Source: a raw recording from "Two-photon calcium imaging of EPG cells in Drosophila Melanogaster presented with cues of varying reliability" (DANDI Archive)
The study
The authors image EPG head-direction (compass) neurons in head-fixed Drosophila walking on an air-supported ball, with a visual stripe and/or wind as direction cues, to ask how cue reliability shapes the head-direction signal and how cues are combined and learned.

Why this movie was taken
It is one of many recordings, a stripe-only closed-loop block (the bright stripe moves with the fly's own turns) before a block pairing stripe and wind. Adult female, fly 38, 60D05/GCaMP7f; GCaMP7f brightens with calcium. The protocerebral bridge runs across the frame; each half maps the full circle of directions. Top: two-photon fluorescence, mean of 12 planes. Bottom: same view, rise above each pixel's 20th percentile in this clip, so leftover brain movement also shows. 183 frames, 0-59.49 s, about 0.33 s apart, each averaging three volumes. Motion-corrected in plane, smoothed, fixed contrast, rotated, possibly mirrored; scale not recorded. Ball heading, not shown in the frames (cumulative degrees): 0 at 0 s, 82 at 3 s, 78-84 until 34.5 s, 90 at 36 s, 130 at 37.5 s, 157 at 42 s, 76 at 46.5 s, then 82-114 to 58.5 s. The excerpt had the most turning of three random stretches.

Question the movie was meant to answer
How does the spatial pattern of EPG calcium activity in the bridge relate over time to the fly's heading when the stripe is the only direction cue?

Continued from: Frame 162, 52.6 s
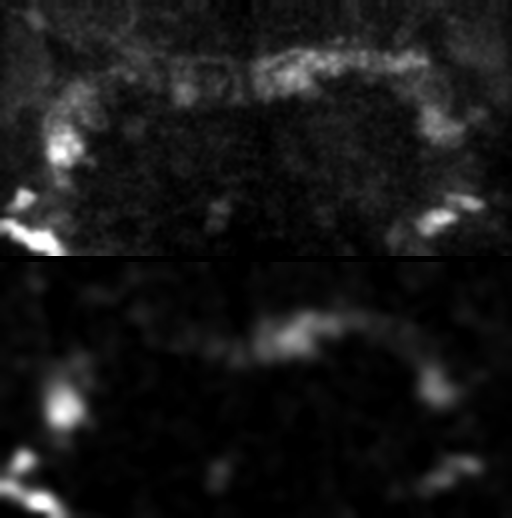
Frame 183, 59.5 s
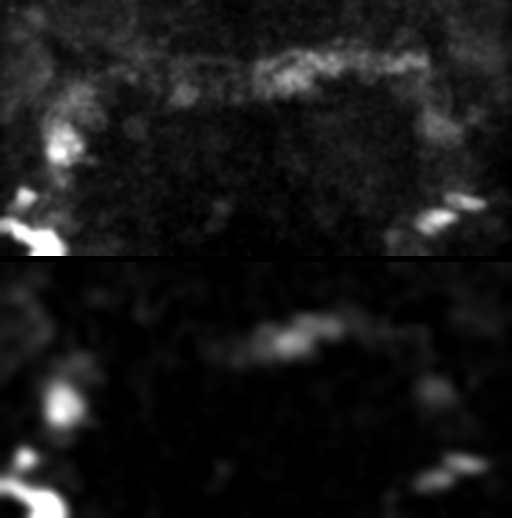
The compass bump stays near the edge of the map and rocks forward and back by about one glomerulus, roughly twice in 7 s. The lateral glomerulus of one half remains dominant throughout. In the other half, EPG calcium shifts toward the outer glomerulus by 53.0-53.3 s, back into the medial patch by 54.9 s, forward again from 57.2 to 58.2 s, and back by 59.5 s. The opposite half follows: the glomeruli beside the midline rise in the forward phases, and the lateral glomerulus's medial neighbour lights in the backward ones.

The ball record rocks in the same order, 99 degrees at 52.5 s, 86 at 54 s, 83 at 55.5 s, 94 at 57 s and 114 at 58.5 s. Small turns driving alternating PEN asymmetry are therefore the likely cause, though the first backward swing is larger than the turn, so some internal drift may add to it. The last backward step comes after the final listed heading. A corner structure thickens late, hinting at slight brain movement, which would not readily produce these matched exchanges.

At 54-55.5 s, with heading at 83-86 degrees, the bump sits close to its 2-4 s position, when heading was near 82. The average offset therefore looks roughly preserved across the silence and the later turns; whether the stripe or stored activity preserved it cannot be separated here.

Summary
EPG neurons form a ring network in which recurrent excitation and broad inhibition can hold one bump of activity. PEN input should move it with turns, while visual ring neurons tie it to the stripe. The bridge carries two copies, so matched shifts in both halves indicate one moving angle. Here the bump rotated forward by about one glomerulus by 2.0 s, reaching the edge of the bridge map during the recorded 82-degree turn, then stopped. With turning nearly absent, its strength fell from about 6 s; the weak bump drifted forward in both copies at 7-10 s and was unreadable from about 14 s. After a weak rise from 33.0 s, the bump returned strongly at 36.6 s as the fly began turning, near its 3-6 s angle rather than the drifted one. It stepped forward, swung back, and jumped forward at 40.2-40.5 s, crossing most of the edge. It returned by 46.4 s during the recorded reversal, then followed small turns with swings of one to two glomeruli until 59.5 s. Lost turning, walking or arousal drive probably caused the silence; walking and arousal were not measured.

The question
Largely yes, while the bump was strong. Across 0-6 s and 37.5-58.5 s its position rose and fell with heading (correlation about 0.87 over 20 listed headings) and moved about one degree per degree overall. Forward moves match heading rises to 82, 130 and 156 degrees, backward moves match the fall to 76, and the small turns after 46.5 s match in order and timing. The average offset before and after the silence was similar, within a scatter of about 20 degrees. The match was not exact: the bump swung back at 37.6-39.9 s with almost no recorded return turn. Nor did a weak bump track: at 7-10 s it drifted one and a half to two glomeruli at constant heading. Bump strength followed turning, not angle, and no angle was readable from about 14 to 33 s. Without darkness or a stripe jump, stripe and self-motion contributions cannot be separated.

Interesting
First, the bump vanished with the stripe present and came back as the fly turned. In another stripe block from this fly it also faded whenever turning stopped, while fly 42 kept a dimmer bump for many seconds. In other work bump amplitude rises with rotational speed, partly through dopamine (PMC9729112), a likely but untested cause here; the weak rise at 33.0 s came before any recorded turn. Leg video, and silencing those dopamine neurons, would test this.

Second, the fading bump drifted forward at constant heading, yet returned near its earlier angle. A weakly driven ring may drift, and the stripe may then reset it. Confidence is low to moderate because the signal was weak. Shifting or hiding the stripe during silence would show whether the returning bump follows it.

Third, the gain was uneven: the first 82-degree turn moved the bump about 45 degrees, while after 46.5 s it moved roughly twice as far as the fly turned. The same glomeruli were involved, so unequal brightness does not easily explain this; drifting offset or stripe correction might. Confidence is moderate. Heading sampled at the imaging rate, with and without the stripe, would test it.

